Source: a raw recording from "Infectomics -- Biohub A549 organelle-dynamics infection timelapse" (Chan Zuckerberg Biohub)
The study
Live A549 human lung adenocarcinoma cells carrying fluorescent reporters were filmed in 3D on Mantis, a combined label-free and light-sheet microscope, under three conditions: uninfected, dengue virus (MOI 5) and Zika virus (MOI 5).

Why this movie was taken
It is one of 81 fields of the Zika well (B4), part of a collection made to record organelle dynamics during infection and compare conditions; it was not chosen for what it shows. Left panel: fluorescence, green = CAAX-mScarlet (plasma membrane), magenta = H2B-IFP (nucleus). Right panel: label-free phase of the same field, one plane. No channel reports which cells are infected. 11 frames, 120 min apart, from 5 h to 25 h after infection (taking the archive's 'hours post perturbation' as the first frame); virus was added before filming. 0.260 µm per pixel. Fluorescence is a projection that may not span the cells' whole depth, shown at fixed contrast with gamma 0.7; the brightest parts can saturate. Bleaching, drift and focus are uncorrected. Fields of one well can overlap, so they are not independent replicates.

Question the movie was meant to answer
Do cell shape, plasma membrane, nuclei and label-free appearance change in the Zika-exposed well between 5 and 25 h, and if so, how and when?

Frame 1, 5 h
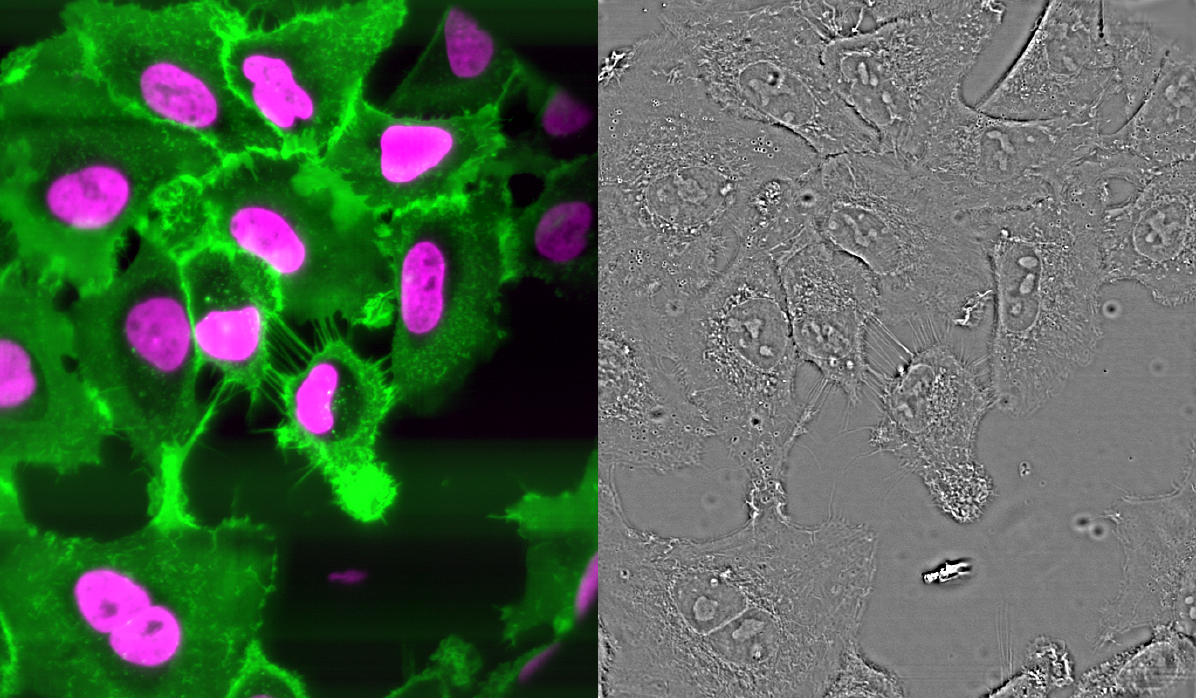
These A549 lung carcinoma cells form a loose epithelial sheet, attached to neighbours and bordered by free space into which they can spread. CAAX-mScarlet is anchored by its lipid tail mainly to the inner face of the plasma membrane, so it reports edges, folds and protrusions; H2B-IFP reports chromatin. In other work, Zika enters by endocytosis, its RNA is translated at the ER, and replication compartments build up beside the nucleus over the following hours, sometimes with vacuolation or death. The film asks whether such changes reach cell shape, membrane or nuclei, though nothing here marks infected cells.

At 5 h the sheet looks healthy: most cells are flat and spread, share membrane-rich contacts, and have smooth interphase nuclei with distinct nucleoli in phase. Fine membrane fibres link a compact cell at the free edge to its neighbour, probably retraction fibres or filopodia, and its thick, bright end suggests a gathered or ruffling membrane. Its nucleus is indented around a zone with small CAAX puncta, probably the Golgi and endosomal region; an early viral compartment cannot be excluded, but such nuclei also occur without infection. One large cell appears binucleate, with two nuclei pressed together, plausibly from failed cytokinesis. This is therefore the baseline, with no clear cytopathic effect.

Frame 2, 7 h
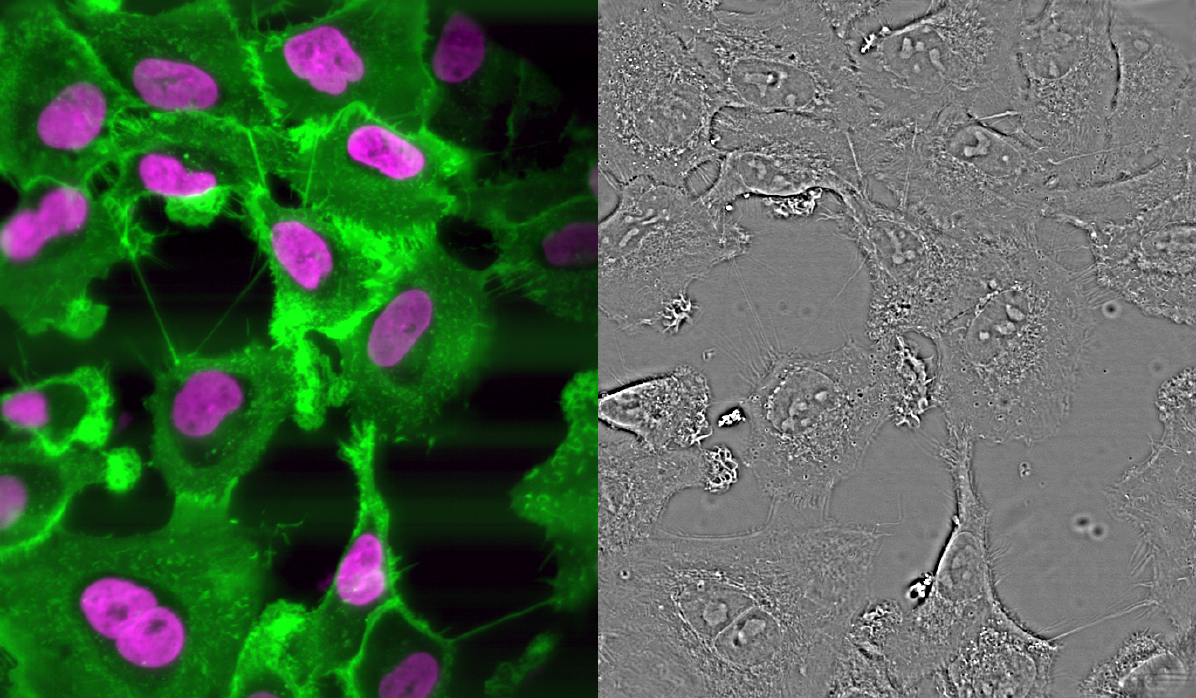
The sheet is rearranging as cells pull apart and migrate, which opens a cell-free gap where the 5 h cells were in close contact. Two long, straight CAAX-positive threads now run across that gap to a cell that still holds a broad attachment to the binucleate cell below. They are probably tethers drawn out as the neighbours separated, though membrane nanotubes would look similar. Thick, ruffled membrane collects at several cell margins, and an elongated cell near the free edge extends a narrow process, consistent with actin-driven protrusion and rear retraction. The total open area hardly changes, so this is local redistribution more than general detachment. With 2 h between frames, several cells cannot be matched confidently.

Nuclei stay intact with clear nucleoli, and the binucleate cell barely moves. H2B has dimmed in nuclei across the field, and uninfected wells show the same drop over this interval, so it is most likely bleaching and says nothing about chromatin loss or infection. One compact cell at the side has a large CAAX-poor zone beside its nucleus, worth following but not evidence of infection. Ordinary A549 motility could explain the rearrangement without a viral effect.

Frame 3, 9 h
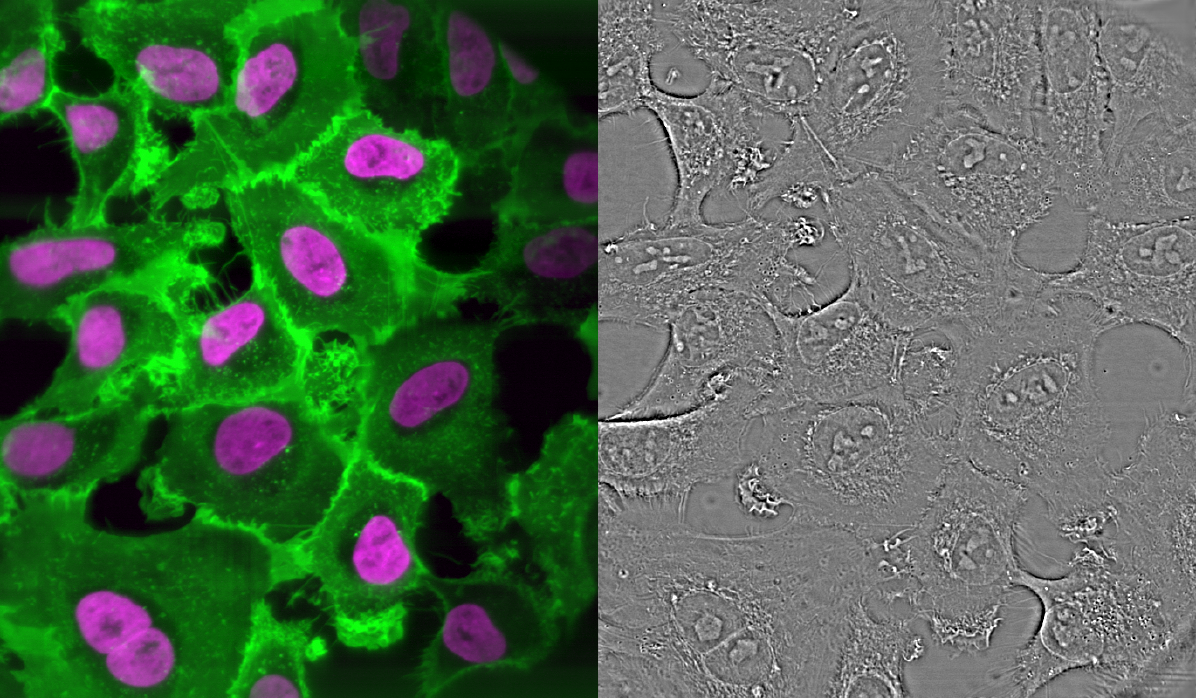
The sheet closes back up: cells crawl into the gap that opened by 7 h and re-form membrane-rich contacts, so that loosening was a passing rearrangement rather than the start of detachment. A compact cell now sits where the two threads ran, possibly the ruffled cell from the gap's upper edge, though a 2 h step leaves this uncertain. The long threads are gone, and only short CAAX-positive fibres cross the small remaining opening. The elongated cell near the binucleate one has shortened and spread, with a fan of ruffled membrane at its free side. Such fans, and the curled folds between cells, suggest Rac-driven actin protrusion, with some membrane probably folding where neighbours collide.

The CAAX-poor zone flagged at 7 h is no longer evident; its likely owner has spread, arguing against a stable vacuole if the match is right. Nuclei remain smooth with clear nucleoli, and no cell shows rounding, blebbing or chromatin condensation. At 9 h the cells look motile and viable, which does not exclude early infection.

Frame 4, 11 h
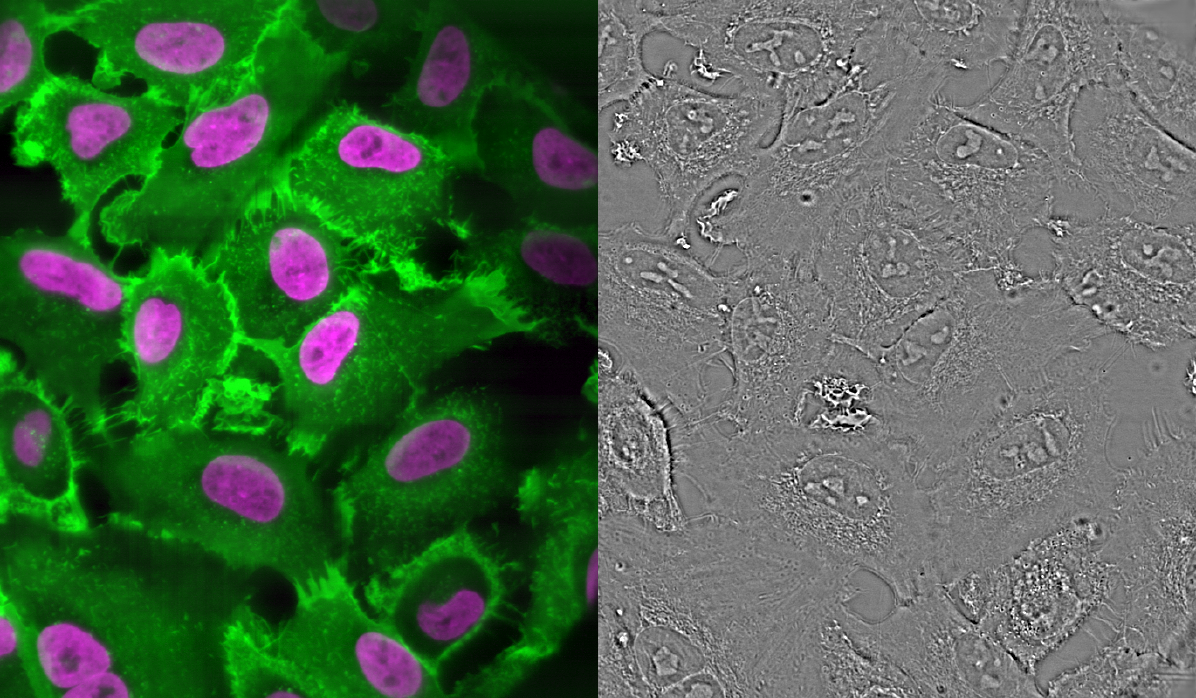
Most of the sheet keeps crawling and spreading, but two cells now look different. At the side away from the binucleate cell, a compact cell holds a crescent-shaped nucleus bent around a large CAAX-poor zone, and phase shows its cytoplasm crowded with coarse granules. It is probably the cell seen there at 9 h, which was already granular but flatter, with a rounder nucleus. At the opposite edge, nearer the binucleate cell, another cell has a small, dim nucleus within a CAAX-poor interior and a thick, fibre-fringed rim. In other work on HeLa cells, Zika's perinuclear ER compartments rise mainly from about 16 h (PMC10754076), so an 11 h notch would be early for one. Uninfected cells in this experiment also show bent nuclei and thick rims around a CAAX-poor interior, so contraction, or a projection that misses part of a taller cell, is at least as likely.

Elsewhere, cells close the gap above the binucleate cell, extend spiky protrusions and gather ruffled membrane beside a central opening. Their nucleoli remain distinct, and no nucleus shows clear fragmentation, so any effect is confined to single cells.

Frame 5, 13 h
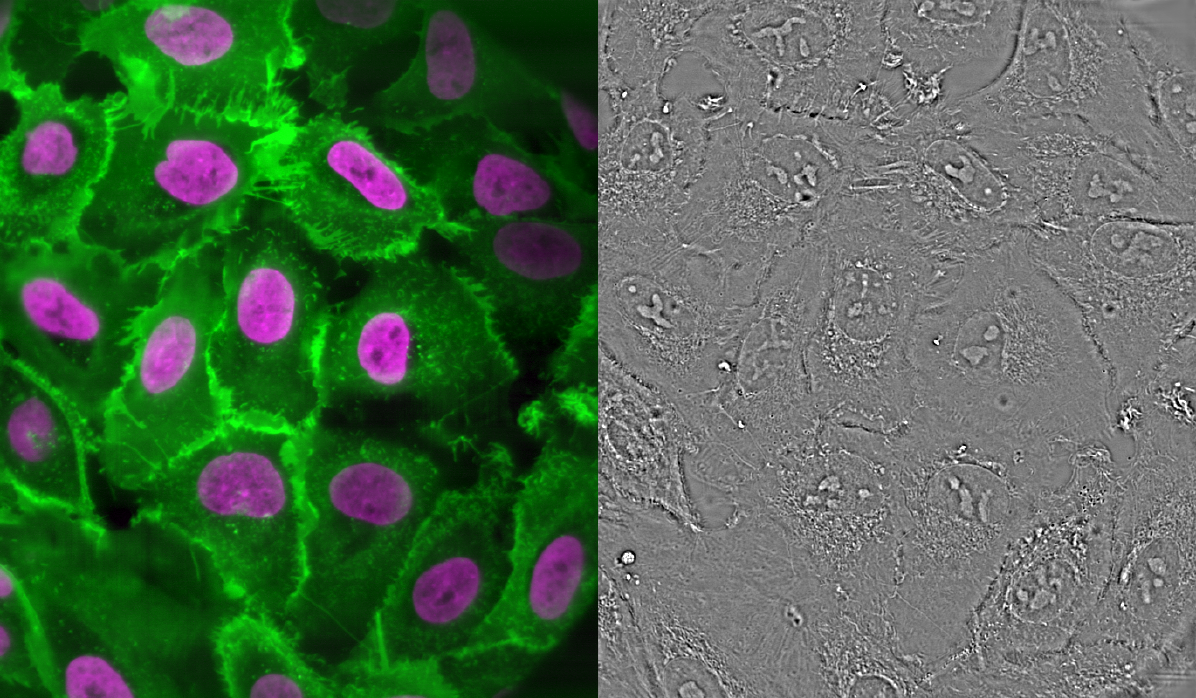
The sheet tightens as cells crawl into the remaining openings and re-form contacts. The central opening beside the ruffled membrane has closed, and spiky CAAX-rich seams now run between the cells around it. The cell with the notched nucleus spreads over the curled gap beside it, and thick fibres bridge it to its right-hand neighbour. These probably reflect actin-rich protrusions interlocking or overlapping as neighbours meet. One central cell shifts toward the open side and fans out a broad arc of lamella; in phase, its granular organelles gather on that side of the nucleus, consistent with polarised migration.

If the match is right, the crescent nucleus seen at 11 h is now a smooth oval and its CAAX-poor zone has largely gone, which weakens that candidate viral effect and favours a passing change in shape or height. Its cytoplasm stays coarsely granular, so early infection remains possible. The thick-rimmed cell at the opposite edge keeps its dim nucleus and granular phase. No nucleus visibly fragments or condenses.

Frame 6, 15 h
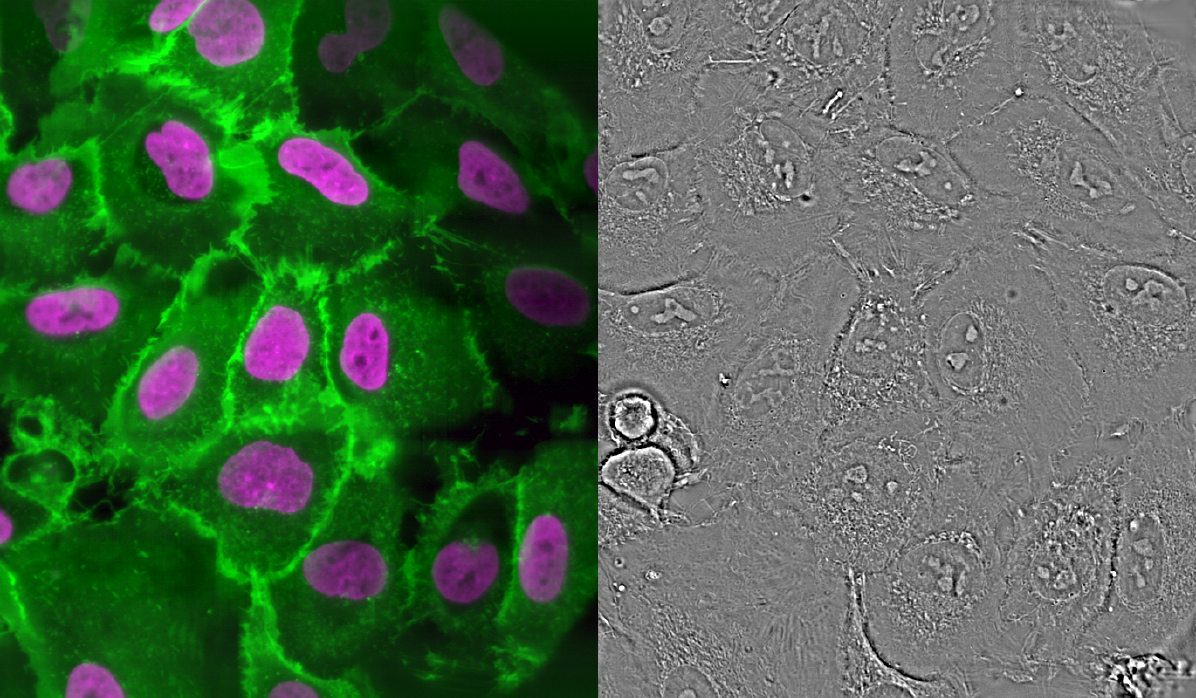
At the side edge, the thick-rimmed cell with the dim nucleus has probably divided. In its place lie two smooth-edged, rounded bodies, strongly refractile in phase and side by side, with CAAX-lined hollows and tangled membrane fibres around them. Pairs of round daughters with the same look occur in uninfected wells of this experiment. The hollows show no obvious H2B, probably because the chromatin sits above the projected layer in such tall cells, so death of one cell into two pieces is less likely but not excluded. A separate, coarse refractile mass has appeared at the lower corner, partly outside the field; it may be a dying cell or debris.

The compact granular cell at the opposite side again has a CAAX-poor zone capping its nucleus. If the match holds, the recovery noted at 13 h was temporary, and an organelle or viral compartment remains possible. The notched nucleus has narrowed beside a CAAX-poor area with puncta, another candidate, though nuclei also bend in uninfected cells.

Elsewhere the sheet holds together: a central cell narrows between its neighbours as membrane-rich seams form, and the fibres beside the notched cell give way to a broad membrane patch, probably overlapping lamellae.

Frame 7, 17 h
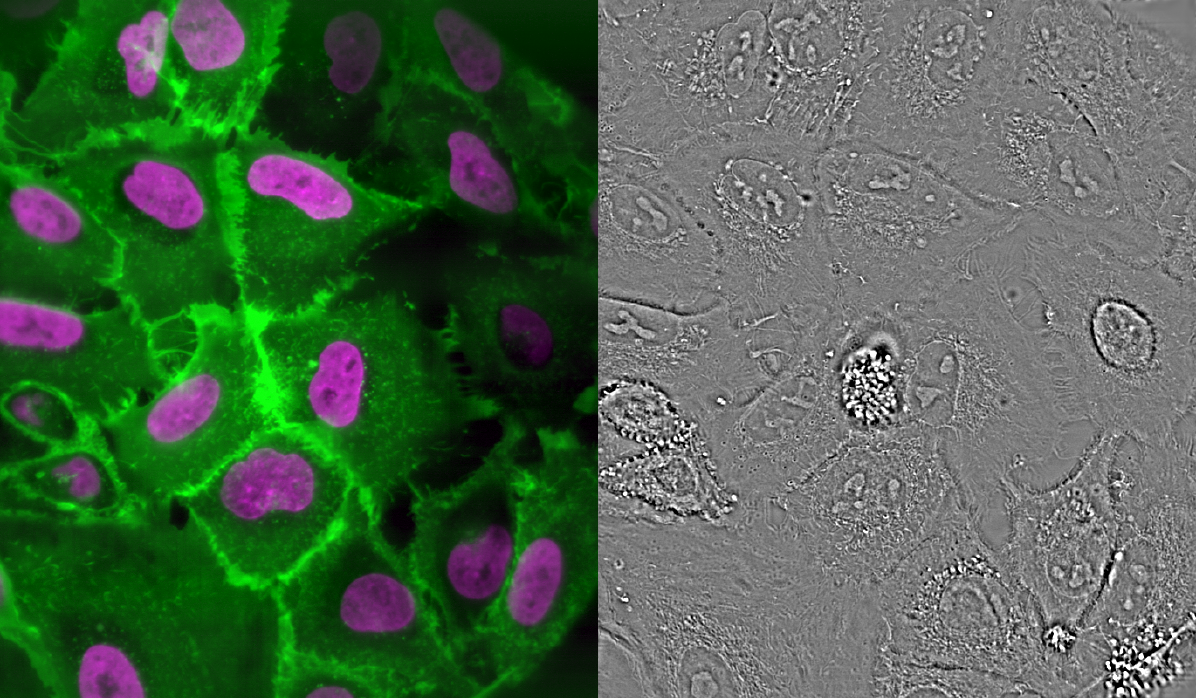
The narrow central cell is probably dying. Its nucleus has left the projection, a mass of coarse, highly refractile beads sits in its place in phase, and its neighbours now meet around a dense CAAX patch. Such beading suggests apoptotic blebbing with extrusion from the sheet; cells dividing in the uninfected wells keep a continuous outline and usually show condensed chromosomes, so mitotic rounding is less likely. The refractile mass in the lower corner has also become strongly beaded, a possible second dying cell.

The two bodies at the side edge have become a pair of small, compact cells, each with a small H2B-positive nucleus, a membrane-rich border and coarse granular cytoplasm, which supports division of the thick-rimmed cell.

Near the opposite edge, one cell's nucleus is smaller and sharply outlined, with indistinct nucleoli, so early division or damage is possible. The notched nucleus has broadened again, weakening it as a viral sign, while its overlapping membrane patch has resolved into a straight contact with its right-hand neighbour. Fibres bridge a small new opening between separating neighbours.

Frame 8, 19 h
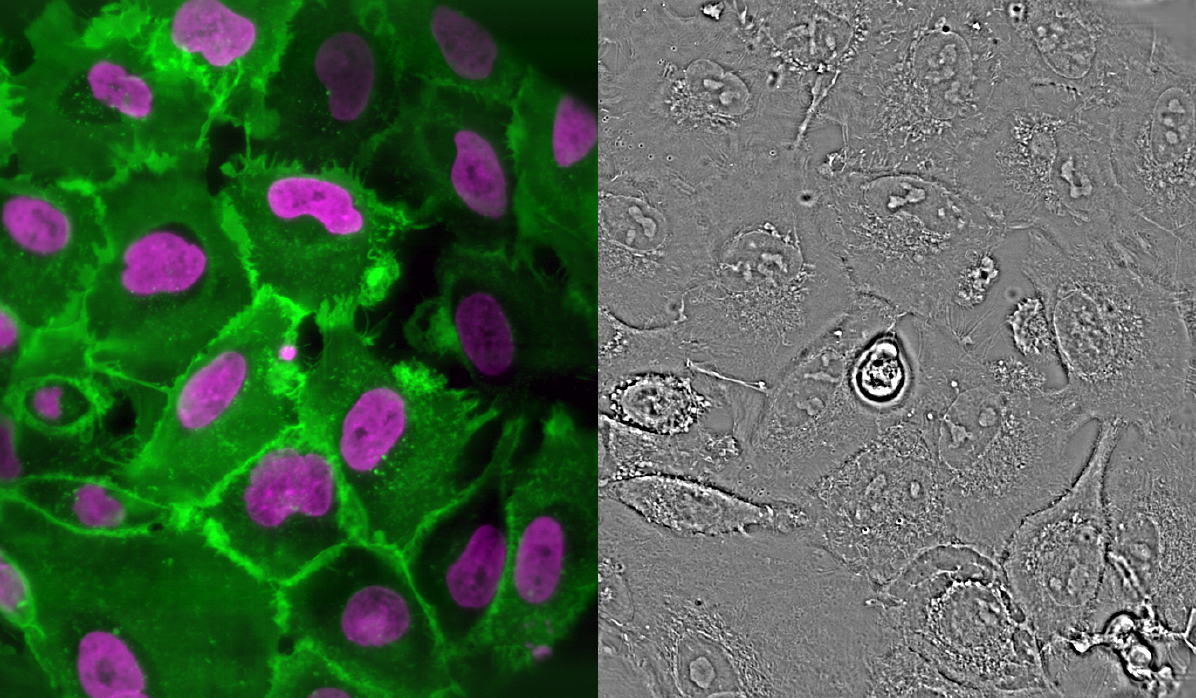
The beaded central cell has died, probably by apoptosis with extrusion. It has shrunk to a smooth, strongly refractile sphere, and a small, bright H2B-positive bead lies there beside a CAAX patch, with no daughter nuclei nearby. The bead is plausibly pyknotic chromatin. Its neighbours stay flat and attached, and fine fibres cross a small opening beside it.

The notched cell stays flat, but the nucleus of its right-hand neighbour has bent into a bean shape around a granular zone. Several CAAX-rich clumps without H2B have appeared toward the opposite side, two matching granular bodies in phase; they may be fragments of the dead cell or local ruffles. In the lower corner the beaded mass has become stringy, with a faint H2B spot, which suggests a second death.

The presumed sisters have moved apart, one elongating into a spindle and the other still compact. The sharply outlined nucleus is now larger and surrounded by granular, spread cytoplasm, arguing against progressive damage. Death remains confined to a few cells, and whether Zika caused it cannot be told here.

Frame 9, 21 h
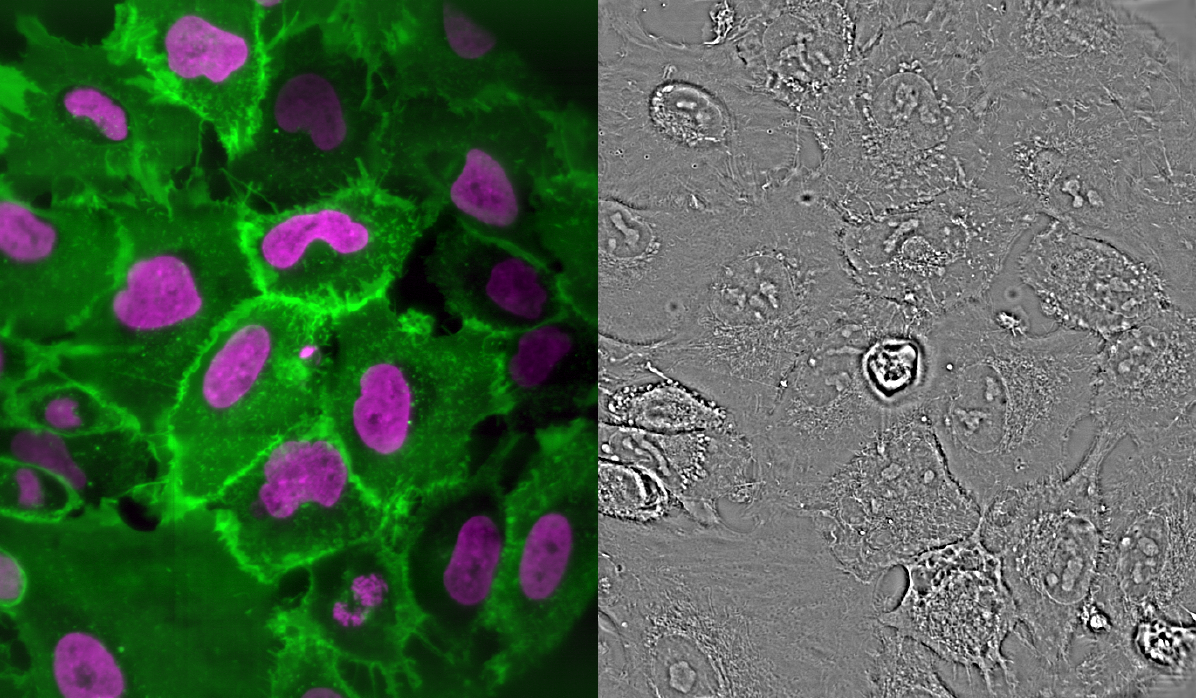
A cell in the lower part of the sheet has sharply reorganised its chromatin: its smooth, round nucleus of 19 h is now two irregular groups of dense H2B clumps. The cell has pulled in its body, leaving spiky CAAX-rich fibres at its margin and a coarse, crowded cytoplasm in phase. Mitosis, perhaps with poorly aligned chromosomes, is plausible; a dividing cell in an uninfected well also stays flat and spiky, so incomplete rounding is no argument against it. Apoptotic fragmentation remains possible, and one frame cannot decide or show a Zika cause.

The bean-shaped nucleus of the notched cell's right-hand neighbour has bent into a deep crescent around a zone where phase shows a rounded structure. This makes it a candidate for a perinuclear viral compartment, and the hour fits, since in HeLa cells these rise from about 16 h (PMC10754076). Crescent nuclei also occur in uninfected wells, so ordinary deformation is not excluded. The earlier notched cell itself now has a broad nucleus with only a shallow irregularity.

The dead central cell's H2B bead and refractile body persist, so its remains have not been cleared, while its neighbours have largely sealed the adjoining opening. At the side edge, the spindle-shaped presumed sister has probably shortened into a compact cell. Most other nuclei remain intact.

